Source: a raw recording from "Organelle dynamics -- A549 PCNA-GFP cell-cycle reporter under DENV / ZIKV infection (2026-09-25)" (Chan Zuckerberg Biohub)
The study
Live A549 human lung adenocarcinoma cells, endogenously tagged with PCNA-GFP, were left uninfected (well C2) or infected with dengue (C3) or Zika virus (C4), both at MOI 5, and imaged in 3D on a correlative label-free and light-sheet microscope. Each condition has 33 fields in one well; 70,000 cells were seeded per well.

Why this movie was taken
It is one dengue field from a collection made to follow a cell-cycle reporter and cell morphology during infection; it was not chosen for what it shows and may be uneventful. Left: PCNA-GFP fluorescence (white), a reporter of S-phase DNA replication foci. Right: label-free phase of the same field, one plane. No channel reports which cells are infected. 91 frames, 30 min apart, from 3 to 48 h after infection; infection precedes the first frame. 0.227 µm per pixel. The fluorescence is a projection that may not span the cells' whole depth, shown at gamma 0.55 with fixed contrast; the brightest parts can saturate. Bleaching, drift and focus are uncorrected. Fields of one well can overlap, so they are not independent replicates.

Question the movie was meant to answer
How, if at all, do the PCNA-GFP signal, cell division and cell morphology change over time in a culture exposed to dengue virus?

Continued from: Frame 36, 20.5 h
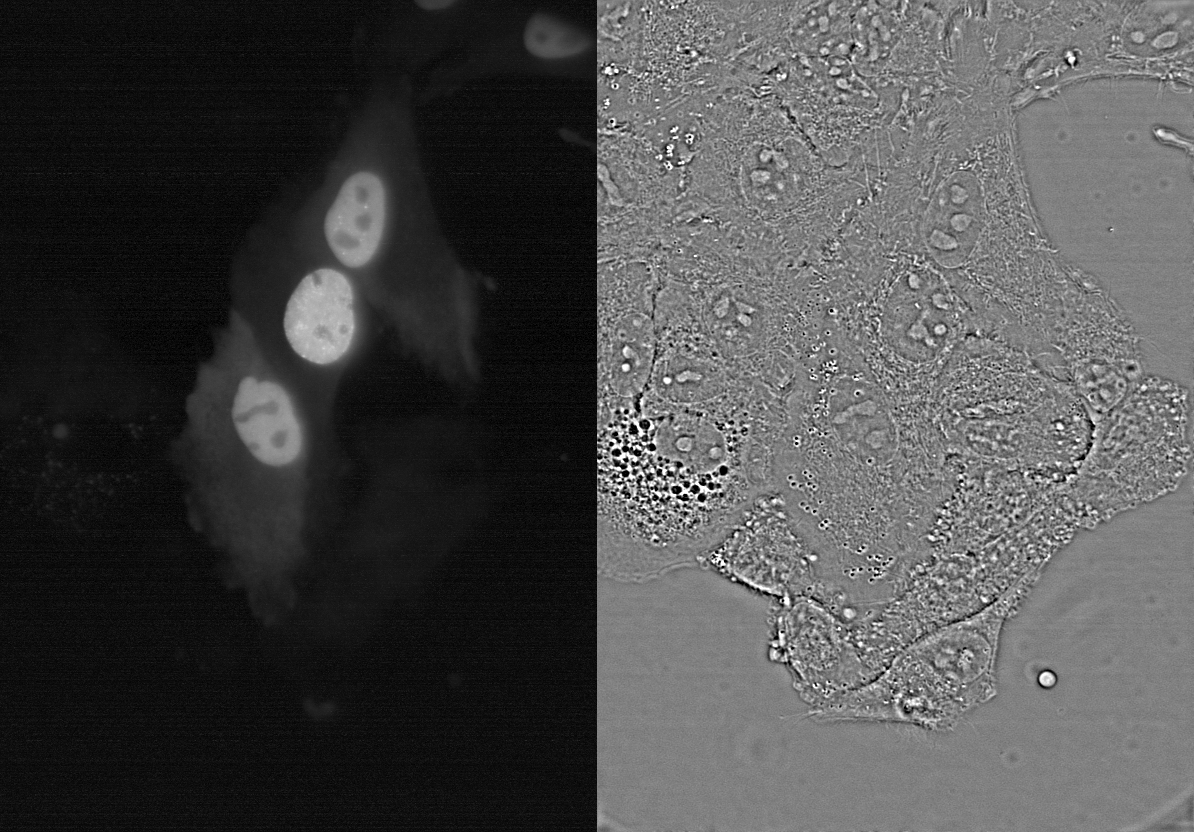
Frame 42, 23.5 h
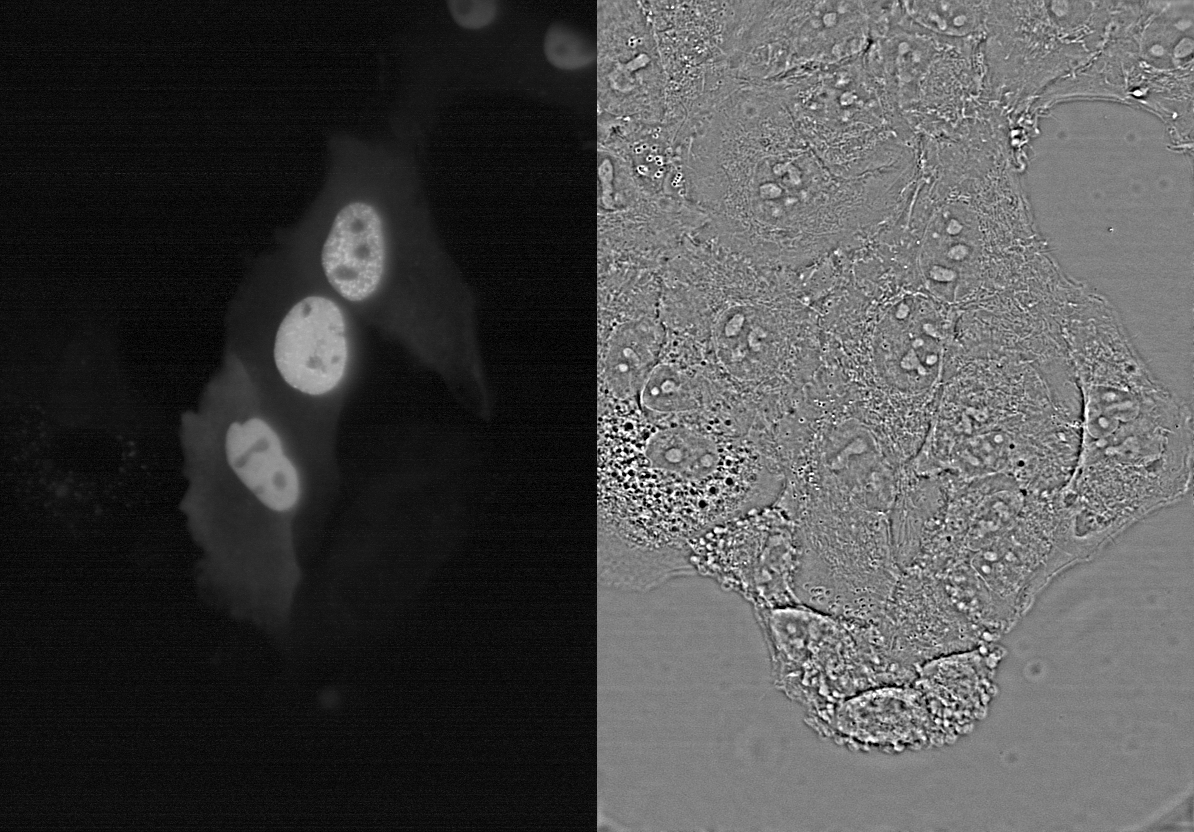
The upper older cell has entered S phase after more than 17 h without clear foci, showing that it was in a long G1 or reversible quiescence. Its few specks at 20.5 h multiply by 21.0 h and become a burst of bright foci by 21.5 h. This nucleus-wide build-up favours replication over local repair. From 22.0 h the foci become more even and less intense while still sparing the nucleoli, probably as clamps spread over more early-firing sites.

The PCNA-positive daughter loses its last faint spots and keeps a nearly smooth, intact nucleus, fitting G2. About 4.5 h after its foci collapsed it has not divided, well beyond its mother's G2, so it is delayed, though not clearly arrested. The lower older cell remains focus-free.

At the island's tip, a cell contracts at 22.5 h and rounds by 23.0 h; granular, blebbed bodies occupy its place by 23.5 h. Division is likely, but chromosomes are unresolved. None of these differences identifies infection.

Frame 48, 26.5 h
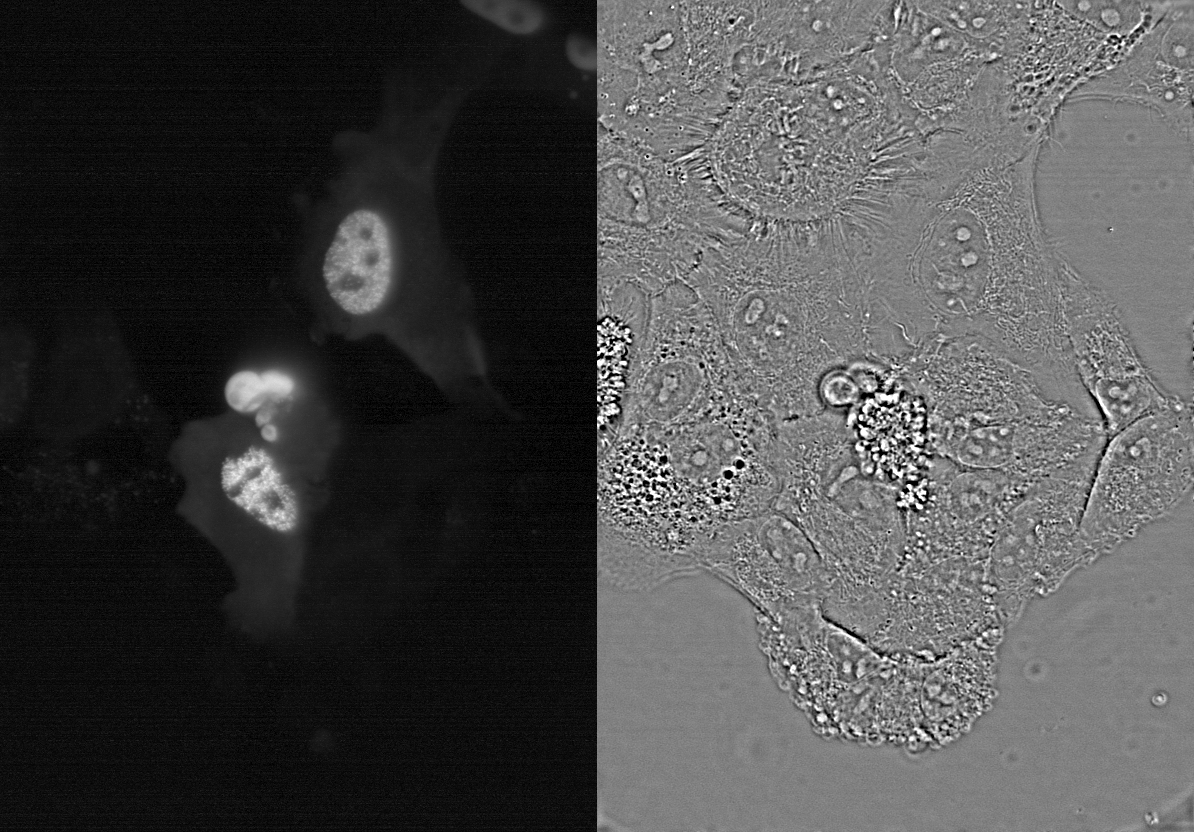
The PCNA-positive daughter dies abruptly, probably by apoptosis, about 7 h after its replication foci collapsed. Its nucleus is smooth and intact at 26.0 h; by 26.5 h its PCNA lies in bright, rounded bodies beside a shrunken, granular, heavily blebbed cell. Mitosis would instead be expected to spread PCNA more dimly through one rounded cell, though a failed mitotic entry between frames cannot be excluded. A neighbour next to the droplet-rich cell collapses into a similar blebbed mass by 25.5 h and stays that way, so it too is probably dying.

A spread cell at the upper outer edge begins to fill with phase-dark vacuoles from about 26.0 h, clearly by 26.5 h. Swollen ER or endosomes could look like this. Zika infection induces such vacuolation in muscle cells (PMC7508361), but nothing here shows a viral origin.

The lower older cell enters S phase: foci appear at 24.5 h, peak in brightness by 25.0 h, then become finer. It starts about 3.5 h after the upper cell, which continues replicating.

The tip cells have respread, supporting division. A large upper cell contracts on retraction fibres at 26.5 h with rod-like central structures, probably chromosomes, so mitosis is likelier than stress.

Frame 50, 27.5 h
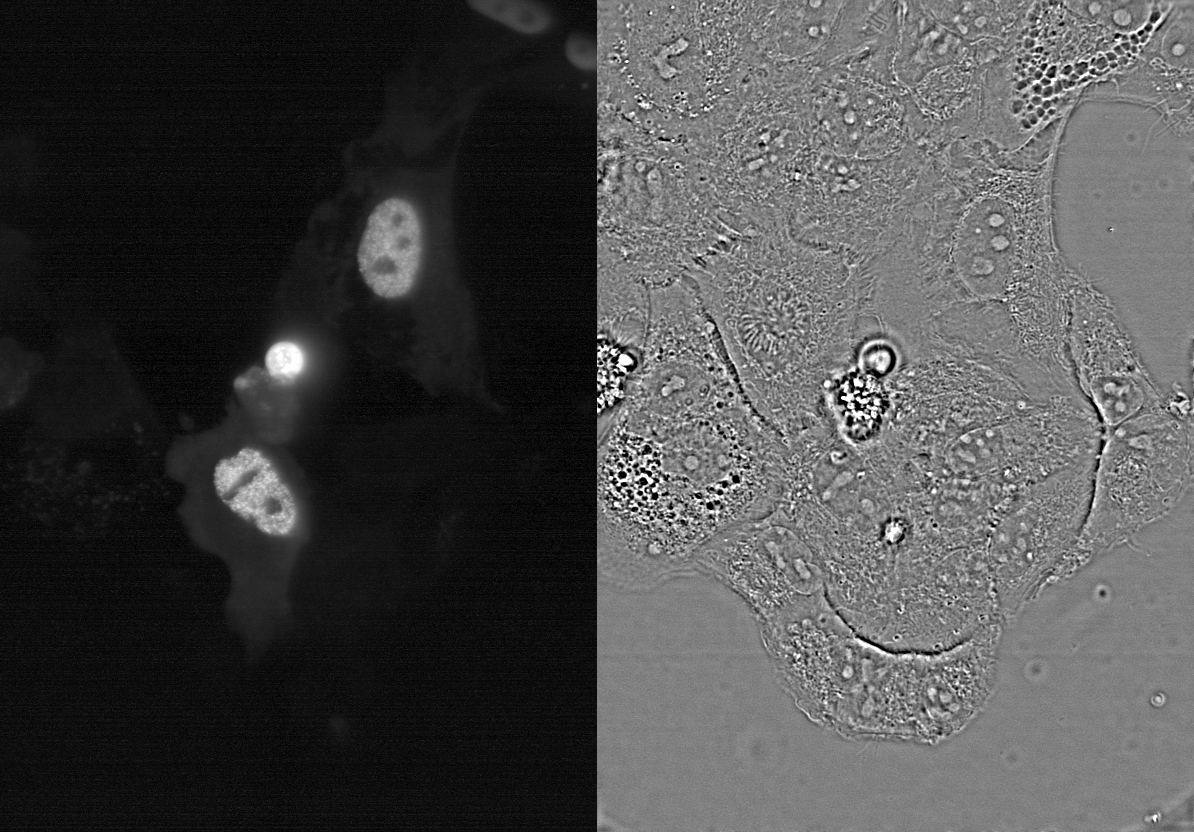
The dead daughter is condensing, which supports apoptosis. Its separate PCNA-bright bodies give way to one rounded body with satellites by 27.0 h and a compact, brighter sphere by 27.5 h, attached to a shrinking granular remnant with little PCNA. A soluble protein would be expected to escape a lysed cell, so the retained signal suggests that membranes remain largely sealed, although PCNA trapped in condensed chromatin is possible. A separate fragment remains on the neighbouring cell.

Both older PCNA-positive cells keep replicating beside it. The upper one has fine, even granularity about 6 h into S, and the lower still has more distinct foci.

The large contracted upper cell respreads by 27.0 h. Two possible nucleolated areas lie there by 27.5 h, favouring completed mitosis over stress, though cleavage was missed. Below it, another cell has lost clear nucleoli and holds rod-like structures in a radial array, probably chromosomes in prometaphase. Division therefore continues alongside death, with infection status still unknown.

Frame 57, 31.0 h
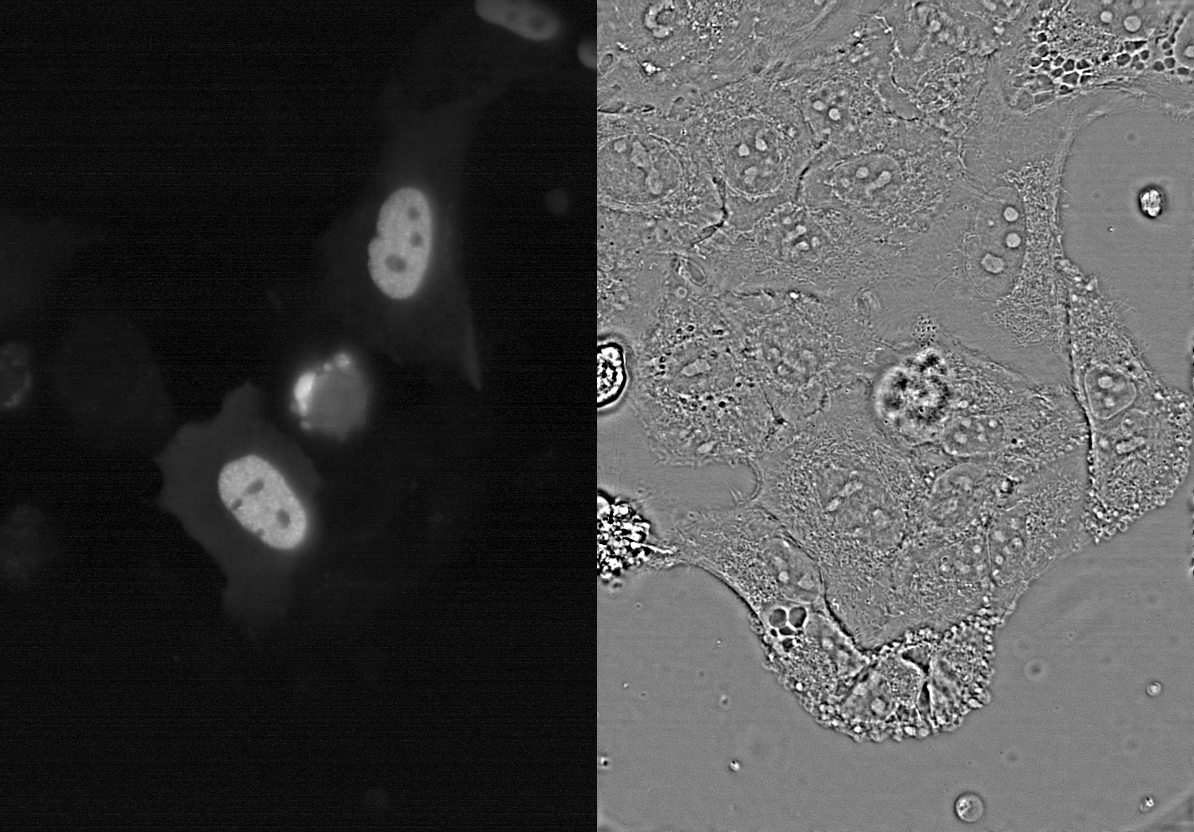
The dead daughter is moving into a later stage of corpse breakdown. Its compact PCNA-bright sphere persists to 30.0 h, breaks up at 30.5 h, and by 31.0 h gives way to a weaker crescent and small bodies around a dim, swollen remnant that is less refractile and vacuolated. Membrane failure (secondary necrosis) could explain this; so could engulfment by the adjoining cell, since the corpse now overlies it.

The droplet-rich cell collapses between 30.0 and 30.5 h into a shrunken, blebbed mass and leaves bare substrate. It stays that way at 31.0 h, so death is likelier than mitosis. Vacuoles pack the cell at the upper outer edge into a honeycomb, and a second upper cell develops them from about 28.5 h. Vacuoles also appear near the tip from 30.0 h. This suggests organelle swelling under stress, possibly viral. The bead-like blebs on the tip cells, which fluctuate from frame to frame, are weaker evidence because uninfected cells show them too.

The probable prometaphase cell contracts on retraction fibres at 28.0 h and respreads by 28.5 h, fitting rapid mitosis, but cleavage is unseen.

Both older PCNA-positive cells lose most of their foci and level off at faint mottling by about 30 h, roughly 9 h after S entry in the upper and 5.5 h in the lower. Replication may be nearly complete, but neither shows clear coarse late-S foci, so slowing or stalling remains possible.

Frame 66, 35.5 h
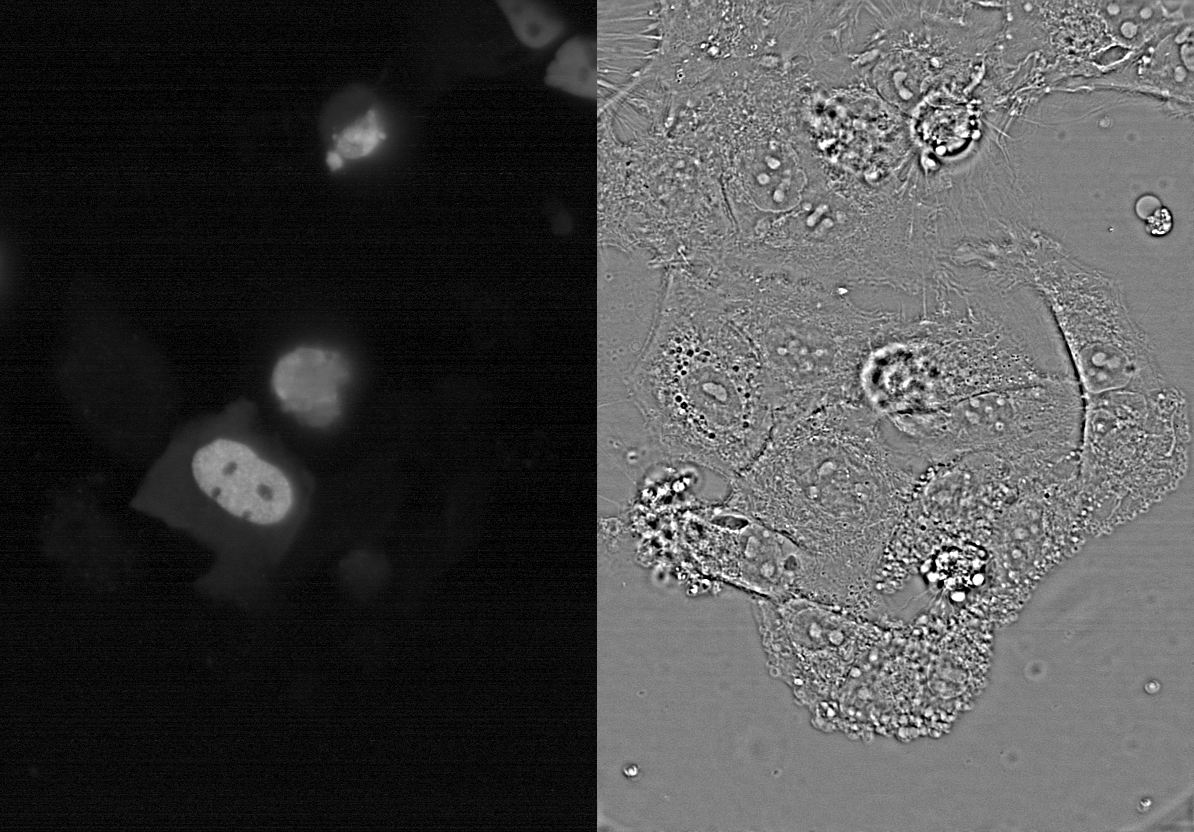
The upper older PCNA-positive cell collapses, probably by apoptosis, within one 30 min interval. Its PCNA has stayed nearly smooth, with clear nucleolar gaps, through 35.0 h, fitting S-phase completion and G2. By 35.5 h a bright irregular mass and a separate blob lie in a shrunken, blebbed cell trailing retraction fibres. Mitosis should spread PCNA more evenly, but aberrant mitotic entry remains possible. The daughter died similarly in apparent G2; two cells cannot establish a pattern or a viral cause.

Division has not stopped. Near the upper island's inner edge, a spread cell draws in by 33.5 h and has cleaved at 34.0 h, with a narrow bridge between two halves that flatten again by 34.5 h.

A neighbour near the tip contracts at 32.0 h, compacts by 33.0 h and never respreads, so it is probably dead. Another in the upper island collapses by 33.5 h and stays granular. The tip cells lose their large vacuoles but remain blebbed and spread, suggesting tolerated stress.

The dead daughter's bright crescent fades into a dim, even body. This retained signal weakens simple lysis; engulfment remains unproven. The lower older cell, about 11 h after S entry, keeps only faint mottling, fitting late S or G2.

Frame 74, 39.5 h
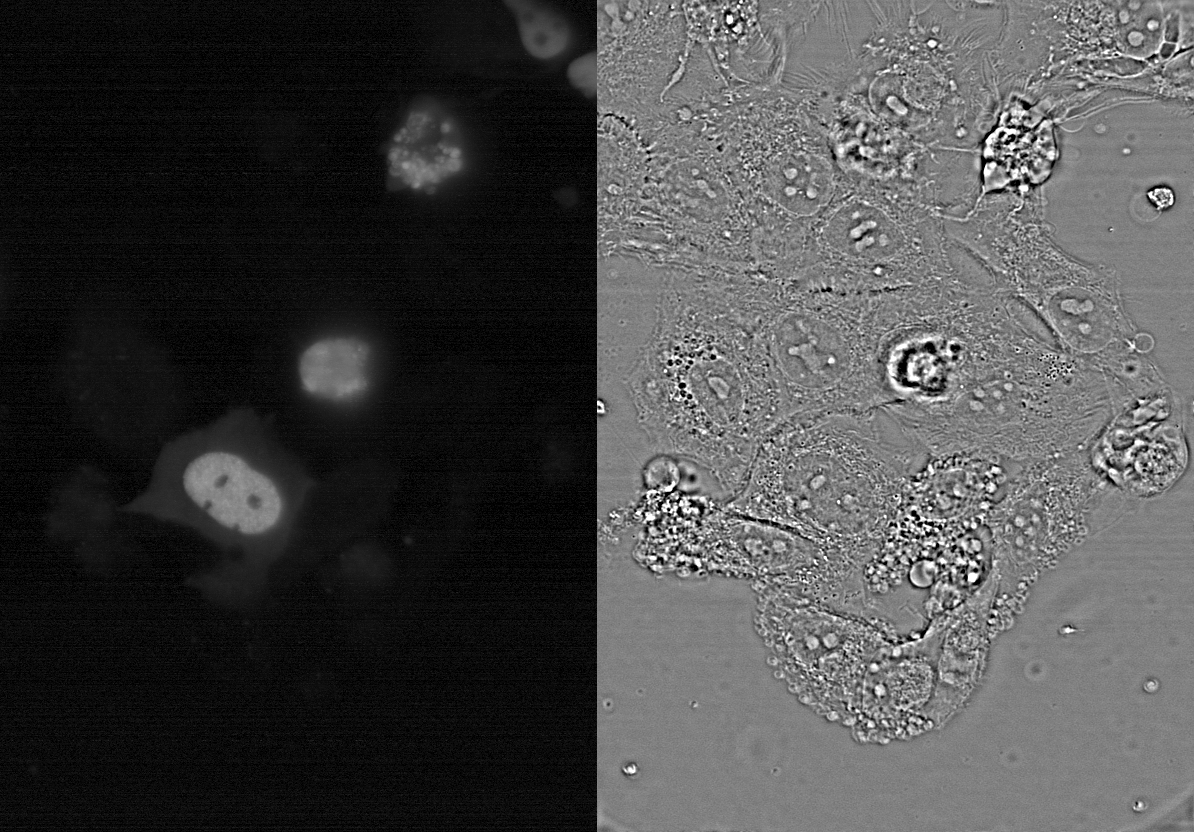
The upper older PCNA-positive cell is completing apoptosis. Its collapsed mass fragments into many PCNA-filled bodies by 36.0-37.0 h, and these surround a dim centre by 37.5-38.0 h. With no cleavage or respreading by 39.5 h, successful mitosis is ruled out, though the trigger could still have been a failed mitotic entry. Retained PCNA suggests that many of the blebs stay sealed.

Death continues among cells without clear PCNA-GFP. The lower cell of the pair on the side margin collapses between 37.0 and 37.5 h. By 39.0 h it is a smoother, less refractile body, and the corpse above the tip and another on the opposite margin gain clear bubbles. This swelling probably reflects secondary necrosis. The dead daughter slowly compacts within a sharp phase boundary over its neighbour, which is compatible with engulfment but not proof.

The lower older PCNA-positive cell survives with nearly smooth nuclear PCNA, 15 h after S entry. It is probably in G2, but has not divided. Tip cells remain spread and nucleolated despite blebbing, so stress is not uniformly lethal; any dengue contribution remains unreadable.

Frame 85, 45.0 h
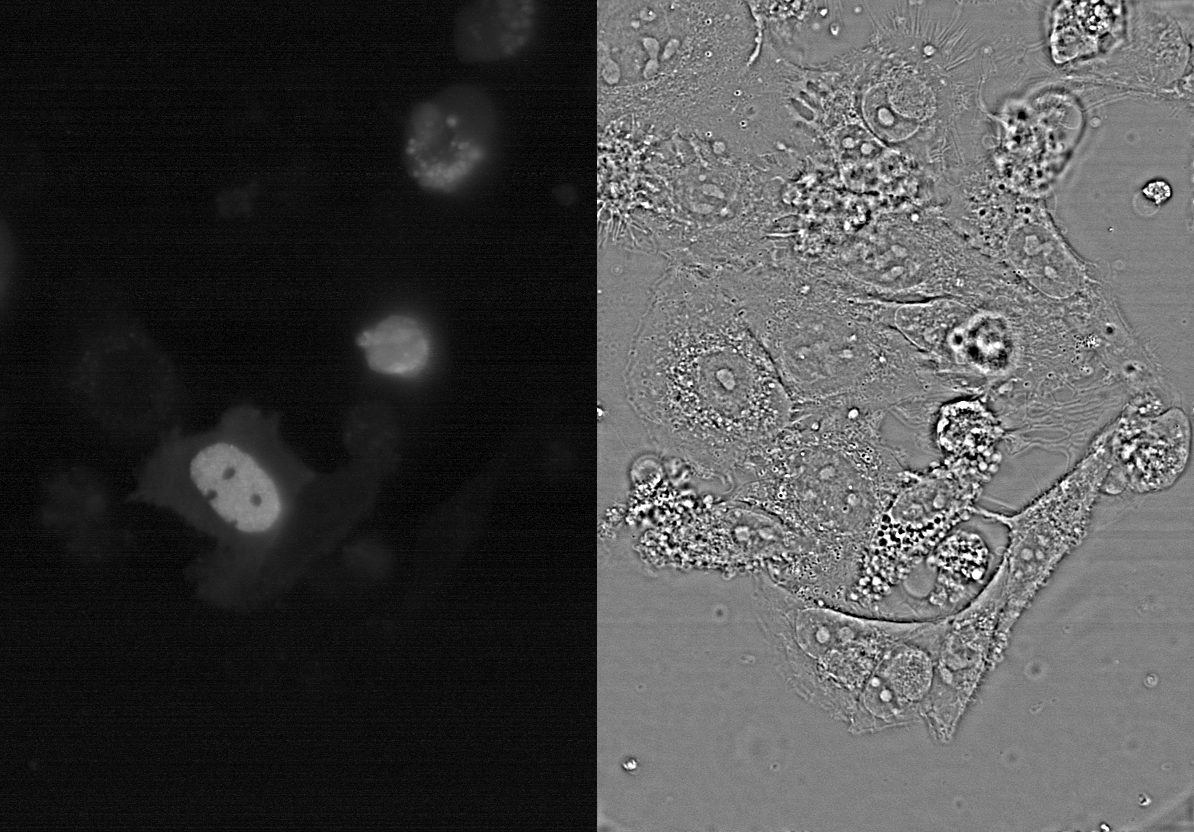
Death spreads to another PCNA-positive cell, the heavily vacuolated one at the island's upper outer edge. Its nucleus, smooth with a nucleolar gap at 40.0 h, is squeezed into a crescent by 41.0 h beside a blebbed cell body and collapses into irregular bright PCNA by 41.5 h. By 45.0 h only dim signal with a few spots remains, and it has not respread, so death is likelier than mitosis. Its long vacuolation makes paraptosis-like death as plausible as apoptosis. An untagged upper-island cell also collapses by 42.0 h and stays granular.

The upper older cell's corpse swells into a smooth blister faintly filled with PCNA, probably entering secondary necrosis. The dead daughter keeps its signal and shifts across its neighbour, still compatible with engulfment or simple attachment.

Bare substrate opens near the tip from about 41 h; surviving cells stretch around it with taut, concave edges, suggesting actomyosin tension across lost contacts. A spread cell between this gap and the dead daughter retracts into a blebbing strip at 42.5 h and compacts into a granular body by 43.0 h, so it is probably dying.

The lower older PCNA-positive cell remains intact and focus-free but undivided, 20.5 h after S entry. Prolonged G2 or arrest now seems likely, though its cause, including dengue, cannot be assigned.

